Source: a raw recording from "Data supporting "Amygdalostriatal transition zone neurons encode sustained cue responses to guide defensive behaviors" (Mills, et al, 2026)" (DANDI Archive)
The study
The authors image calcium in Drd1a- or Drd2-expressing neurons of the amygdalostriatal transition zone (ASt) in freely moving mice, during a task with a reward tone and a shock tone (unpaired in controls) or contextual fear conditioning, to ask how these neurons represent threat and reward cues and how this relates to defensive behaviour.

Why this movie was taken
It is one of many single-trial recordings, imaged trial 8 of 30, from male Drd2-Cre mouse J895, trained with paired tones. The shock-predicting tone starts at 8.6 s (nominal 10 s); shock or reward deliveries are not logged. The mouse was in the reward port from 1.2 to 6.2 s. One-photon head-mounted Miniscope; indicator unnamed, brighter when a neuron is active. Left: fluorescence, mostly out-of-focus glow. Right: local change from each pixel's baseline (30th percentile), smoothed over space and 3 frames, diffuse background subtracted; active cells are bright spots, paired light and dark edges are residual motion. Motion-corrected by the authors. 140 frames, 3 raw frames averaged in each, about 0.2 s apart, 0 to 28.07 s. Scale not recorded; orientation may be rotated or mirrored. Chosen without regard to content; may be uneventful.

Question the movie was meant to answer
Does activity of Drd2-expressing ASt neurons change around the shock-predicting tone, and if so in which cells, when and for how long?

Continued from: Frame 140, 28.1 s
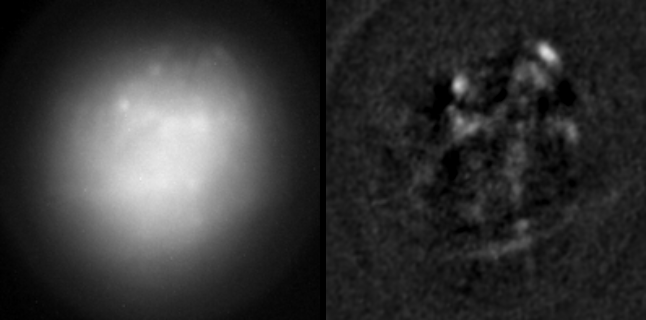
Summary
Drd2-expressing ASt neurons resemble striatal projection cells. In such cells, excitatory input drives spikes and calcium entry, which the indicator reports with a slow tail, and dopamine usually dampens excitability through Gi/o-coupled D2 receptors. Activity was uneven before the tone. A central source and several others were elevated at 0.0 s and declined together with the whole field, which lost about 9% by 8 s; bleaching or light-source settling probably contributes, since other clips of this dataset also dim early. Around port exit, an isolated cell appeared by 5.7 s and a spot beside the central source brightened by 6.5 s. The tone at 8.6 s was followed within about 0.3 s by a field-wide rise that reached 3% by 9.3 s, then by a forked vessel shadow. One round neuron climbed from about 10.5 s, peaked at 12.9 s and returned to baseline by 23 s. A second spot, beside the flank source, rose from 12.9 to 14.3 s, decayed, and brightened again at the same place from 25.8 s. The glow jumped about 7% at 18.6–19.0 s, near the tone's nominal end and fast movement, and ebbed from 20.4 s.

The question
This movie answers only partly. Out-of-focus Drd2-expressing cells and neurites, taken together, probably do respond at once: the glow steps up by 3% after a flat pre-tone second, while the mouse is nearly still and the vessel brightens less than tissue. Shock-tone trials from two other mice also step up at the tone. The rise falls back within about a second as a vessel darkens, so its true length is hidden. Among resolved cells there is no clear onset burst. One probable neuron, faintly active at about 7–8.5 s, climbs from 10.5 s while the mouse is still, is near peak at 12.9 s, has lost a fifth by 13.7 s and keeps about a third at 18 s. It then overlaps the second glow and fades by 23 s, so it is elevated for roughly ten seconds or more, including indicator decay. Its two-second lag leaves tone, ensuing movement or an unlogged shock possible. The larger rise at 18.6 s could follow tone end, shock or movement; in the neighbouring ventral tail striatum, about 40% of indirect-pathway neurons responded to footshock but only about 8% to tone beeps on the training day (PMC9897731). One trial cannot establish cause.

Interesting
1. A vessel darkens within about a second of both glow rises, at 9.1–9.9 and 19.0–19.4 s, the first while the mouse is still. Activity or arousal may raise blood volume, which would then shade the calcium signal and shorten it. Confidence is high that it is a vessel and low to moderate that blood volume changes, since focus could also shift. Labelled plasma or a calcium-independent fluorophore would separate these.

2. The field-wide rise near the tone's end is more than twice the one at its start, and outlasts the movement. It could be a shock or movement signal carried by many Drd2-expressing cells. Confidence is moderate that it is neural and low for its cause. Logged shocks, omitted-shock trials and finer movement tracking would test it.

3. The same small neuron beside the flank appears to fire at about 14 s and again at 26–28 s, and a marginal source bright at 0.0 s returns at 25 s. These may be repeated bursts unrelated to the tone, which warns against reading any one late transient as a cue response. Confidence is moderate; aligning all trials to tone and to movement onset would show whether they are cue-locked.

